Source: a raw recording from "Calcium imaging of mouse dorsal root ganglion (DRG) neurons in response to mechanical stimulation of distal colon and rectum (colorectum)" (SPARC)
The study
The authors image dorsal root ganglia (DRGs) ex vivo, still connected to the mouse colorectum, to characterise how colorectal sensory neurons respond to mechanical and chemical stimuli and where they lie.

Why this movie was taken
It is one of many recordings, not chosen for what it shows, and may be uneventful. It films the T13 DRG of mouse 20200901 (saline group; sex and age not given). VGLUT2 neurons express GCaMP6f (brighter when calcium rises); widefield. The file name indicates graded colorectal distension, 15 to 60 mmHg; onset times are not recorded. Only a small share of the neurons serve the colon. Left: fluorescence as deposited, reduced in size. Right: same field, aligned, each spot's rise over baseline relative to its surroundings (black none, white 4%), lightly smoothed in space and time. The right panel hides field-wide changes; focus shifts, movement or debris can light it up, and rings or crescents during shifts are probably dust. One frame in 7 of 1225 was kept (175), so brief events can be missed. No time stamps; complete recordings of this series last about 30 to 35 s. Scale unknown.

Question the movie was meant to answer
Do any neurons in this ganglion change calcium during colorectal distension, and if so which, when and how?

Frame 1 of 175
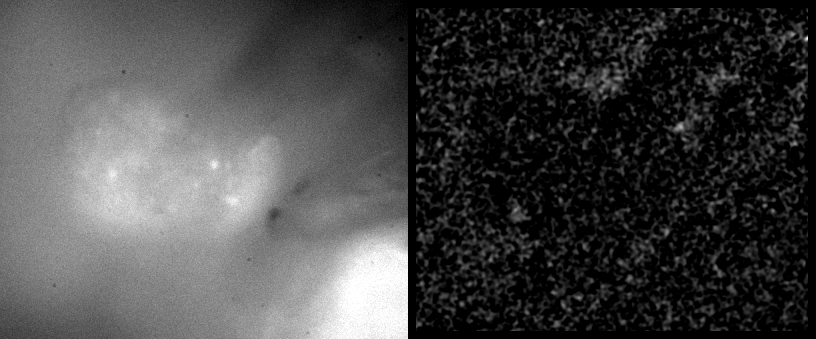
The T13 dorsal root ganglion holds the cell bodies of sensory neurons, each sending one branch toward the periphery and one toward the spinal cord. The few that serve the colorectum have endings in the gut wall. Stretch opens mechanically gated channels there, and spikes travel up the axon; when they invade the soma, voltage-gated channels admit calcium, which GCaMP6f reports in the VGLUT2 neurons. Graded distension therefore asks which somata are recruited, and whether they fire briefly or throughout the stretch; in other work, low- and high-threshold colorectal afferents differ in the pressure that recruits them.

At this point the ganglion appears mostly quiet. It stands out as a pale, lobed body with a diffuse glow from many out-of-focus neurons, and three compact somata are much brighter than the rest. Steady brightness could mean high resting calcium, strong expression or an unhealthy cell, so it does not show firing; none of the three stands out in the change map. That map is mostly noise, with faint patches just outside the upper border and at the narrow end, probably slight tissue movement. A weak, roughly cell-sized patch low in the broad lobe could be a neuron, but one frame cannot establish a calcium rise, nor whether distension has begun.

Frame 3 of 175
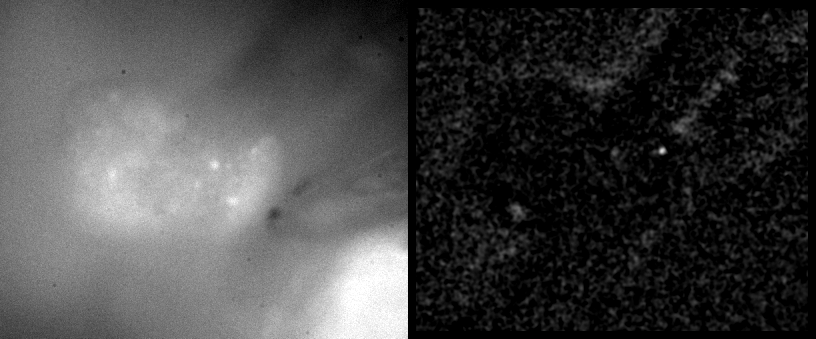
One neuron in the narrow lobe, near its upper border, is probably raising its calcium. GCaMP6f in a compact, soma-like spot brightens in two successive steps, from nothing distinct to the strongest point in the change map, and a small spot becomes visible at the same place in the ganglion itself. If the recording has the usual length for this series, the rise took roughly 0.4 s, fast enough for a burst of spikes invading the soma and opening its voltage-gated calcium channels. The three steadily bright somata show no matching rise, so this is not a general brightening.

The neuron could be a colonic afferent recruited by early distension, but with onset unknown, spontaneous firing fits equally well. The weak patch in the broad lobe persists without growing, so it remains unproven. The elongated streaks outside the ganglion look more like tissue movement than neurons.

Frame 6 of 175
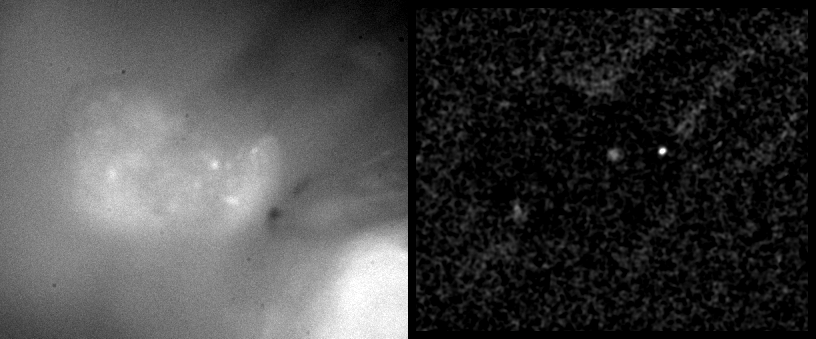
A second neuron is probably joining the first. Next to one of the steadily bright somata, near the junction of the two lobes, a rounded patch grows step by step from barely above noise, while the bright soma itself shows no matching rise. The patch is dimmer and wider than the first spot, which would suit a larger or deeper cell blurred by overlying tissue. A slight focus shift beside a bright soma remains possible, though the steady, compact growth argues against it.

The first neuron keeps gaining calcium over what would be about half a second at the usual recording length. It shows no decay, so it is probably still firing: repeated spikes would add calcium faster than pumps and buffers remove it, although slow GCaMP6f kinetics could also prolong a short burst. Two cells rising close together hint at a shared drive such as gut stretch, but coincidence is not excluded. The broad-lobe patch still does not grow.

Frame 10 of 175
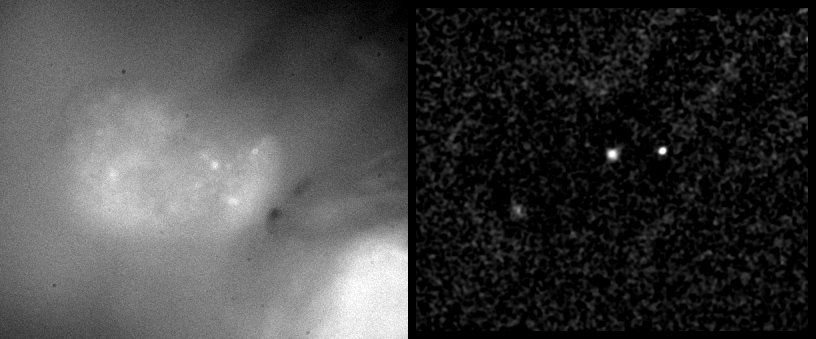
The second neuron's calcium is climbing steeply, so it is very probably a real responder. GCaMP6f in its soma rises at every step until it nearly matches the first neuron, and a small spot now shows in the ganglion itself, separate from the steadily bright soma beside it. The first neuron reaches its peak, roughly 9% above its surroundings, and levels off. In mouse DRG somata the GCaMP6f signal of a single spike is gone within 1 to 2 s, and closely spaced spikes sum [PMC6513768]; a climb this long and stepwise therefore suits a train of spikes in each cell.

The whole ganglion, with its nerve, begins to slide by a small fraction of a soma's width at about frames 8 to 10. Other distension recordings of this series slide at the same frames, so this is probably the gut pulling on its nerve as the first pressure step arrives. Both neurons began rising at least a second before that, which favours spontaneous firing over stretch for these two.

A faint signal at the upper border of the broad lobe comes and goes within about a second, possibly one short burst. The broad-lobe patch persists weakly and remains undecided.

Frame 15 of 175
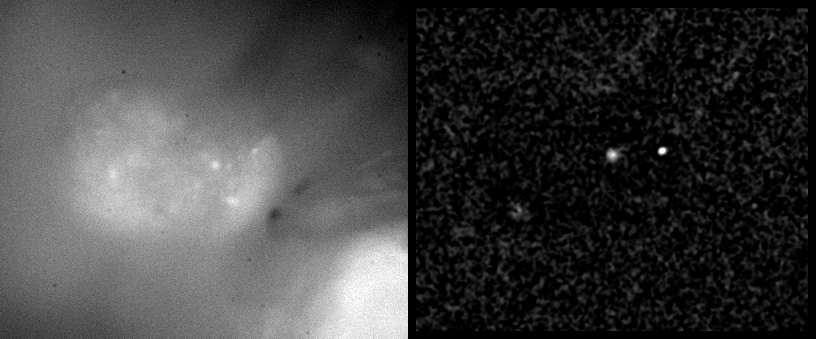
The second neuron, near the junction of the lobes, has passed its peak and is now losing calcium, probably because its firing has slowed or stopped. GCaMP6f in its soma holds near its maximum at first, then falls by about a fifth over roughly the last 0.6 s at the usual recording length, so pumps and buffers are now removing calcium faster than spikes add it. The indicator's own unbinding blurs exactly when spiking ended.

The first neuron has slipped a little from its peak and then holds, as shown by its small spot in the ganglion itself, where the map's ceiling does not apply. It has probably kept firing at a lower rate. Such different courses in neighbouring cells argue against a shared focus shift.

The ganglion's slide ends and it stays in its new position, so the gut is probably being held stretched now. Neither neuron gains calcium as that happens, which is not what a stretch-driven low-threshold afferent should do; two spontaneously firing cells fit better, though a colonic origin is not excluded.

The broad-lobe patch stays weak and ragged without rising, so it remains undecided.

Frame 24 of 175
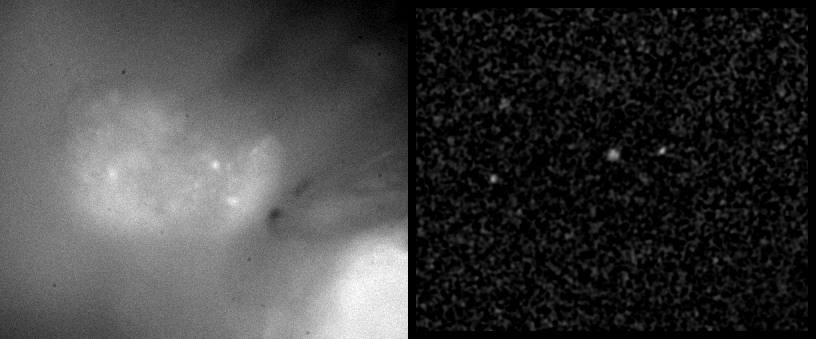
Both active neurons are now clearing calcium, probably because their firing has slowed or stopped. The first neuron drops off the map's ceiling and loses about half its signal over about 1.7 s at the usual recording length. Calcium from a single spike would be cleared from a DRG soma within 1 to 2 s [PMC6513768], so such a gradual decline would suit a few remaining spikes on top of clearance.

The second neuron's decline was not simple. GCaMP6f there brightens again modestly partway through, then fades, which could mean a second, smaller burst. The ganglion stays in its displaced position throughout, so if that marks a held stretch, both cells relax during it. Because both had begun before the displacement, fading spontaneous bursts fit at least as well as adaptation.

A third neuron is probably starting near the outer edge of the broad lobe, level with the steadily bright soma, where a compact spot strengthens over about the last second. A weaker signal appears at the upper border of the lobe in the last steps. The earlier broad-lobe patch holds and then sinks to noise within about a second, a course that would suit a deep, blurred soma already active at the start and now clearing calcium, although its onset was not seen.

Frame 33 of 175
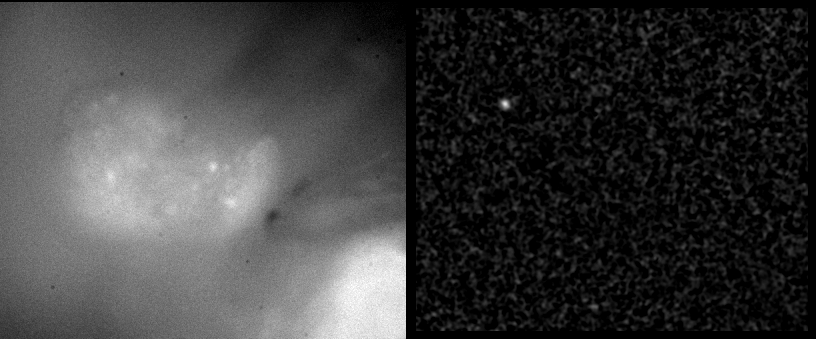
The ganglion's activity is shifting to another cell: a fourth neuron, at the upper border of the broad lobe, is probably now firing while the earlier responders fall quiet. GCaMP6f there stays weak at first, then climbs step by step into the only distinct signal in the change map. The climb takes roughly 0.7 to 0.9 s at the usual recording length, which suits summed calcium from a spike train, and it began while the ganglion was still.

The third neuron, near the outer edge, loses half its signal within about 0.4 s and reaches noise after about 1.3 s. That matches the 1 to 2 s in which mouse DRG somata clear GCaMP6f signals after spikes [PMC6513768], so a single short burst is likely. The second neuron returns to baseline first. The first lingers, brightens slightly once more and then drops out around the final shift.

That shift returns the ganglion toward its starting position, so it probably marks the release of the first pressure step. The fourth neuron therefore seems to begin late in a held stretch rather than at its onset. A slowly recruited afferent is possible, but unrelated spontaneous firing explains this timing more simply.

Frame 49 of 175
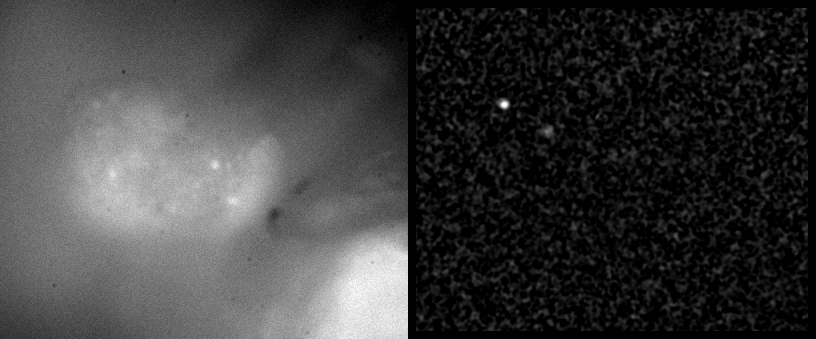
The fourth neuron, at the upper border of the broad lobe, is holding its calcium up and is probably still firing. GCaMP6f in its soma dips slightly just after the ganglion's shift, then climbs to its brightest level within about 2 s at the usual recording length and stays near it. Because the signal outlasts that shift and stays compact, movement is now a weaker explanation for it. A single brief burst should have begun to fade by now, so continuing spikes fit better.

The ganglion rests near its starting position at first, then slides again at about frames 41 to 43, probably as a second pressure step begins. The fourth neuron was already near its peak before this and makes no jump with it, so its firing does not track the stretch; spontaneous activity is the simpler reading.

A fifth neuron may be joining deeper within the broad lobe. A faint, wider patch appears there about half a second after the slide and strengthens to the end, so this cell could be stretch-driven; its blur would suit a soma below focus. It remains tentative.

The first neuron shows only one faint, brief flicker, and the second begins to brighten weakly in the last steps.

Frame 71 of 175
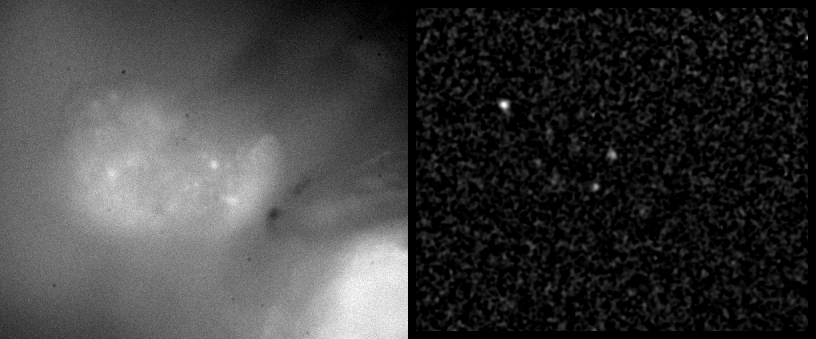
The fourth neuron, at the upper border of the broad lobe, probably paused and then fired again. Its GCaMP6f signal dims from near the map's ceiling over roughly 2.3 s at the usual recording length, then recovers within about 1.2 s. Pumps and buffers would clear calcium during the lull, until renewed spikes reload the soma, so repeated bursts now fit better than unbroken firing.

The fifth cell, deeper in the broad lobe, is now a probable responder: its wide, blurred signal peaks midway and then falls to a weak remnant. The second neuron is active again: a signal at exactly its position beside the bright soma near the lobe junction appears early, persists for about 3 s and peaks near the end. A compact spot between the lobes emerges only at the end and is tentative.

The ganglion slides back at about frames 64 to 66, probably as the second pressure step is released. The fifth cell rose and fell within that step, as a stretch-driven afferent might, although it was fading before the release. The fourth cell does the reverse, dimming during the step and recovering after it, and the second is strongest after release. These opposite changes argue against one shared focus shift and against a common response to stretch; independent spontaneous firing fits most of them.

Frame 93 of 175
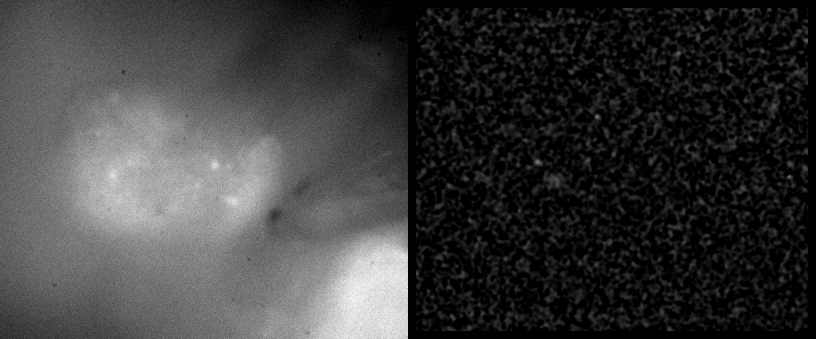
The ganglion's earlier responders are quietening, and the fourth neuron, at the upper border of the broad lobe, has very probably stopped its renewed firing. Its GCaMP6f signal falls step by step from near the map's ceiling to noise over roughly 2 to 3 s at the usual recording length, as expected when calcium removal outpaces entry. It does not recover afterwards, unlike after its earlier lull.

The cell between the lobes now looks like a real, brief responder: its compact signal peaks as the fourth neuron fades, then is lost within about 1.5 s, suiting a short burst. The second neuron, near the lobe junction, sinks, returns weakly for about 1.5 s and fades again, which probably reflects intermittent firing.

A new neuron takes over on the inner side of the steadily bright soma in the broad lobe. Its small, compact signal rises over about half a second around frame 84, then drops back to a weaker level that lasts to the end, so it is probably still firing slowly. Blurred patches nearby stay near noise and remain unproven.

The ganglion slides once more at about frames 74 to 76, probably with a third pressure step. No cell jumps with it; the fourth was already fading and the new neuron rises about 1.5 s later. Separate schedules make a focus shift unlikely and give little support for stretch as the common cause.

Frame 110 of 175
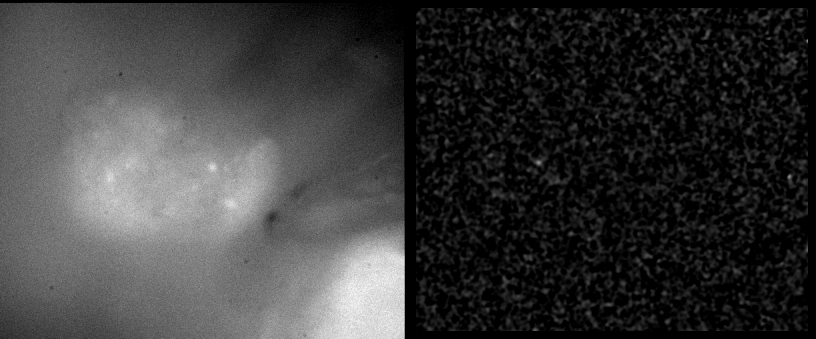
The ganglion's activity stays with neurons inside the broad lobe. The one on the inner side of the steadily bright soma regains calcium at the start and then keeps it raised for about 3 s at the usual recording length. Its compact GCaMP6f signal wavers, but by no more than the noise allows, so a low, fairly steady spike rate is the simplest reading. The bright soma itself shows no matching change.

A second cell, on the outer side of that soma, joins abruptly and is lost within about 1.5 s, suiting a short burst. It lies exactly where the brief responder near the outer edge appeared early on, so this is very probably the same neuron firing again.

The ganglion slides back at about frames 97 to 99 and out again at 105 to 107, probably the end of the third pressure step and the start of a fourth. The outer cell fires in the gap between them, when the gut should be relaxed, and the inner cell passes through both changes without a clear response. That timing favours spontaneous bursting over stretch. Both signals weaken slightly as the ganglion jolts at the end, so movement may contribute there.

The fourth neuron stays quiet. A flicker at the lobe's outer edge is too faint to count yet.

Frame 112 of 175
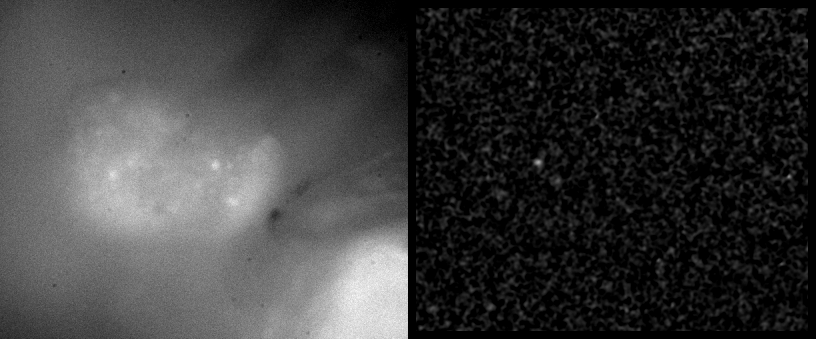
The neuron on the inner side of the steadily bright soma in the broad lobe still has raised calcium. Its compact GCaMP6f signal is the clearest in the change map and strengthens over two steps, but the gain only restores the level it held shortly before the ganglion's jolt. Tissue returning to position and focus explains that without new spikes, and two steps cannot show whether firing has changed. The fading just before was therefore probably at least partly movement.

The brief responder on the outer side of the bright soma does not return, as expected if its burst had ended. A fainter, broader patch on the inner side stays close to noise.

The ganglion remains in its displaced position, so the gut is probably being held at the fourth pressure step. The active neuron was firing before that step began and has not visibly responded to it, so nothing here ties its activity to stretch.

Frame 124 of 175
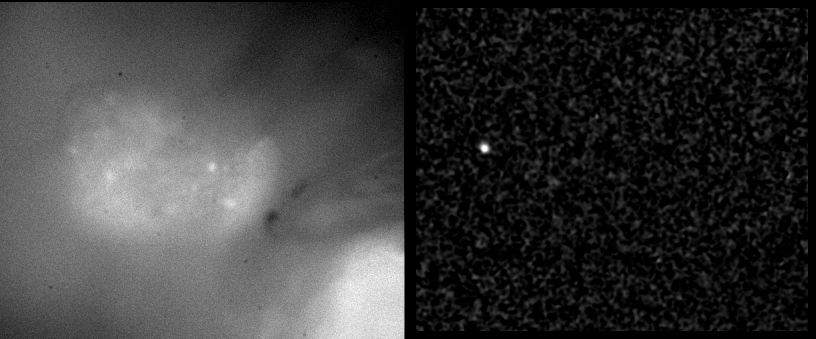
A neuron at the outer edge of the broad lobe is very probably firing, and it is now the ganglion's dominant responder. Its GCaMP6f signal goes from near noise to the change map's ceiling within roughly 0.8 s at the usual recording length, and a small soma appears at that spot in the ganglion itself. The signal peaks at about 10% above its surroundings, as a summed spike train would, and then loses about a fifth over the last second, so firing is probably already slowing; the map's ceiling hides most of this decline. It stays compact through the ganglion's jolt at the end, so movement is an unlikely cause.

Meanwhile the neuron on the inner side of the steadily bright soma fades to a weak remnant within about 1.5 s, beginning before that last jolt. The broader patch beside it stays near noise.

The ganglion is still displaced, so the gut is probably held at the fourth and highest pressure. A high-threshold colonic afferent recruited only then would look like this, and in splanchnic pathways many distension-sensitive afferents have noxious thresholds and adapt quickly [PMC6288476]. The steep rise comes more than a second after the displacement, however, and a spontaneous burst falling there by chance remains possible.

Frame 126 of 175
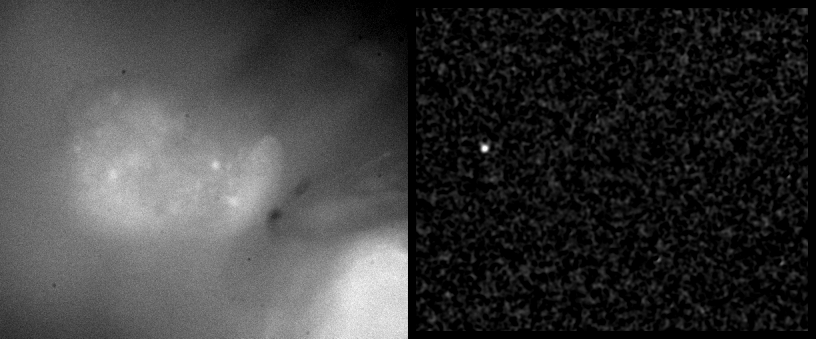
The neuron at the outer edge of the broad lobe is still high in calcium but is clearing it. Its GCaMP6f signal stays compact and near the change map's ceiling, yet it narrows and weakens over roughly 0.4 s at the usual recording length, and the small soma in the ganglion itself has lost more than a quarter of its peak rise. Slower spiking, with pumps and buffers now outpacing calcium entry, would produce this. A change of focus is less likely, because the decline continues one that began before the ganglion's jolt and goes on as the tissue settles.

The neuron on the inner side of the steadily bright soma stays near its weak remnant, and only a faint hint appears at the place of the earlier brief responder on its outer side. Activity is therefore almost confined to one cell.

The ganglion remains displaced, so the outer-edge neuron is probably relaxing while the gut is still stretched. An adapting high-threshold afferent would do so, but a spontaneous burst that is ending would look the same.

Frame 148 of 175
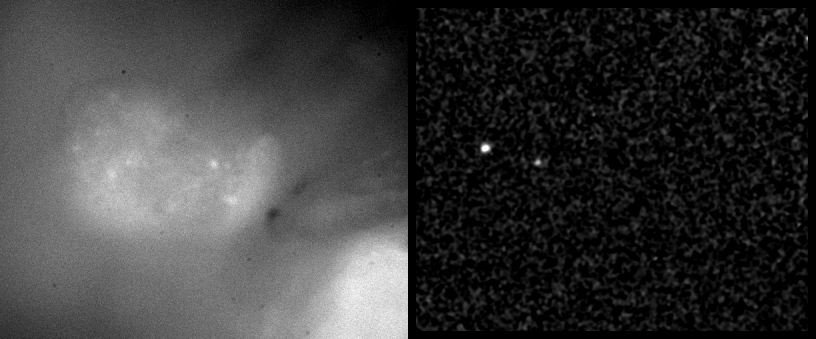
The neuron at the outer edge of the broad lobe probably let its firing lapse and then resumed it. Its GCaMP6f signal dims to about half its earlier peak over the first second or so at the usual recording length, climbs back within about 1.5 to 2 s and stays high. Calcium removal alone cannot produce that recovery, so new spikes probably reloaded the soma before it had cleared.

Two other neurons join as it recovers. The earlier inner cell beside the steadily bright soma becomes active again, at exactly its former position, and keeps its weaker but compact signal for nearly 3 s. The brief responder on the soma's outer side fires two short bursts, one faint near the start and a clearer one around frame 135, each gone within about a second.

The ganglion slides back at about frames 130 to 132 and stays there, probably because the fourth pressure step has been released. The three rises gather within about a second after that, when the gut should be relaxing, so renewed stretch is an unlikely cause. A response to unloading or to recoil of the gut wall is possible, as is chance. The bright somata show no matching rise, making movement an unlikely sole cause.

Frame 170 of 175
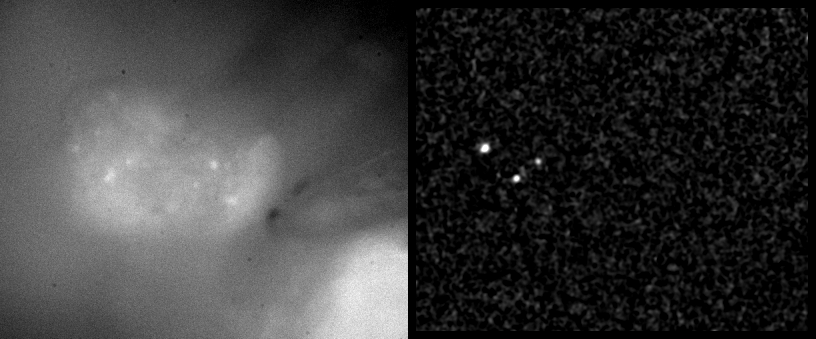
A third neuron in the broad lobe is probably joining the two already active. Its signal lies at the outer flank of the steadily bright soma, about one soma's width from its centre, so it is probably a close, overlapping neighbour; it is a different place from the brief responder seen farther out. GCaMP6f is faint there at first, then climbs steeply to near the map's ceiling within roughly 1.3 s at the usual recording length, which suits calcium summing over a spike train. The bright soma's outline lengthens on that side. A slight sharpening of focus may exaggerate the last step, but the rise began earlier and the other bright somata show none.

The outer-edge neuron stays high for about 4 s, with a shallow sag and recovery, and the inner one stays raised but dimmer, so both are probably still spiking rather than clearing one burst. The second neuron, near the lobe junction, flickers weakly.

The ganglion keeps its relaxed position with only slow drift, so no further stretch is apparent. Three overlapping, sustained responses without one are hard to explain as slowly adapting afferents under a held distension. Spontaneous firing, or activity left over after the stretch, fits better.

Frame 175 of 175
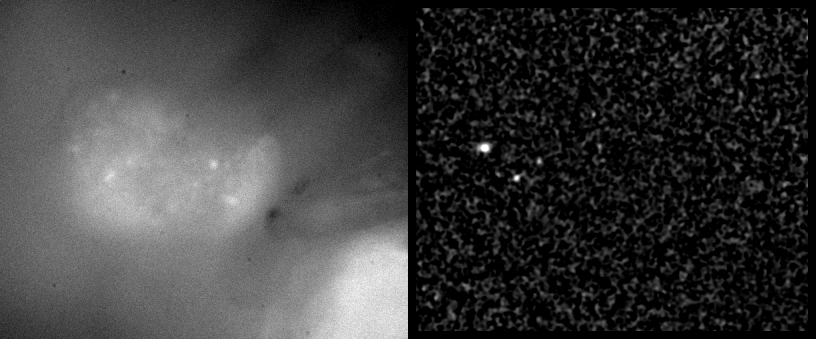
The two neurons beside the steadily bright soma are probably beginning to clear calcium, while the outer-edge neuron keeps its calcium high to the end of the recording. GCaMP6f at the outer flank of that soma holds for about half a second at the usual recording length, then dims slightly over the last two steps; the inner cell weakens too. Fewer spikes would let pumps and buffers overtake calcium entry, but the ganglion also softens slightly, so focus may contribute. The final rise in speckle is field-wide noise, not recruitment. The outer-edge cell's persistence, now about 5 s, suits repeated spiking, and its small soma stays bright in the ganglion itself, where no ceiling hides a decline.

So several neurons in this ganglion very probably changed calcium, some in brief bursts and others for seconds, on staggered schedules. The ganglion's own four slides, probably one per pressure step, give a rough clock. Against it, no neuron rose with every step, two rose before the first, and the last three fire with the gut apparently relaxed. Spontaneous firing therefore explains most of this activity better than distension, though single cells could still be colonic afferents.

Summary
Stretch of the gut wall opens mechanically gated channels in afferent endings. Spikes that reach the soma in the ganglion admit calcium, which GCaMP6f reports, and pumps and buffers then clear it. In this T13 ganglion, a few neurons took turns rather than rising together (times assume about 33 s in all). In the first 2 s, one neuron in the narrow lobe and a second near the lobe junction raised their calcium, then cleared it by about 6 s. A neuron at the upper border of the broad lobe followed, probably pausing and firing again before going quiet by about 16 s. The junction neuron fired again, more weakly, from about 9 to 17 s. A deeper cell in the broad lobe (about 8 to 15 s) and one between the lobes (about 13 to 15 s) joined briefly. From about 16 s, activity moved deeper into the broad lobe: an inner neuron stayed intermittently raised to the end, a neuron on the outer side of the steadily bright soma gave short bursts, and an outer-edge neuron rose at about 22 s, lapsed, recovered and stayed high. A close neighbour of the bright soma joined in the last 3 s.

The ganglion and its nerve also slid by a small fraction of a soma's width, out and back four times, at about frames 8–32, 42–65, 75–97 and 106–130, while dust on the optics stayed still. Other distension recordings of this series slide at the same frames and the shear recording does not, so these are probably the four pressure steps. Earlier work with this preparation used four 5-s steps of 15, 30, 45 and 60 mmHg [PMC6513768].

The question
The movie answers this partly. Several neurons very probably changed calcium: the narrow-lobe cell (frames 1–32), the junction cell (1–30 and 48–92), the upper-border cell (22–83), the deep cell (45–82), the cell between the lobes (69–80), the inner cell (82–175), the outer-side cell (around 24, 105, 127 and 135), the outer-edge cell (113–175) and the bright soma's neighbour (158–175). The signals are compact, return to the same places and keep separate schedules. A sister recording of this ganglion with the same slides shows only one clear compact event, so movement alone does not create them.

Distension probably did not drive most of them. Low-threshold colorectal afferents should respond at every pressure and high-threshold ones at each noxious step [PMC6513768]; here no neuron rises with successive steps. The first two begin before the first slide, several rise in the gaps, and three are active after the last release. The best candidates are the deep cell, which rises and falls within the second step, and the outer-edge cell, which first rises about 1.3 s into the fourth, but each fits once and the latter fires again after release. The step timing is inferred from tissue movement, not from a pressure record, and the cells were not traced to the colon.

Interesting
1. Little activity follows the pressure steps. Splanchnic afferents, whose somata lie in thoracolumbar ganglia such as T13, include few low-threshold muscular endings and many rapidly adapting, high-threshold mesenteric ones [PMC6288476], so a sparse response is plausible and the rest may be spontaneous firing of neurons serving other tissues. Confidence is moderate. Repeated distensions with a recorded pressure trace, no-distension controls and retrograde tracing from the colon would test it.

2. The upper-border and outer-edge neurons probably lapsed and resumed within a few seconds, and three cells rose within about a second after the last release. Intrinsic bursting, or a response to unloading and recoil of the gut, could explain this. Gut contractions are a weaker guess if the bath contained nifedipine, as in earlier work with this preparation [PMC6513768]. Confidence is moderate for the timing and low for the cause. Lidocaine on the nerve, which silences spontaneous firing arriving from the periphery in other ganglia [PMC11017743], would separate peripheral from somatic origin.

3. The steadily bright somata showed no rise of their own; the late signal at one of them comes from a spot about a soma's width from its centre. They could be healthy but unstimulated, or have high resting calcium, damage or indicator overexpression. Confidence is low. Testing their response to high potassium or nerve stimulation, with a viability dye, would help.

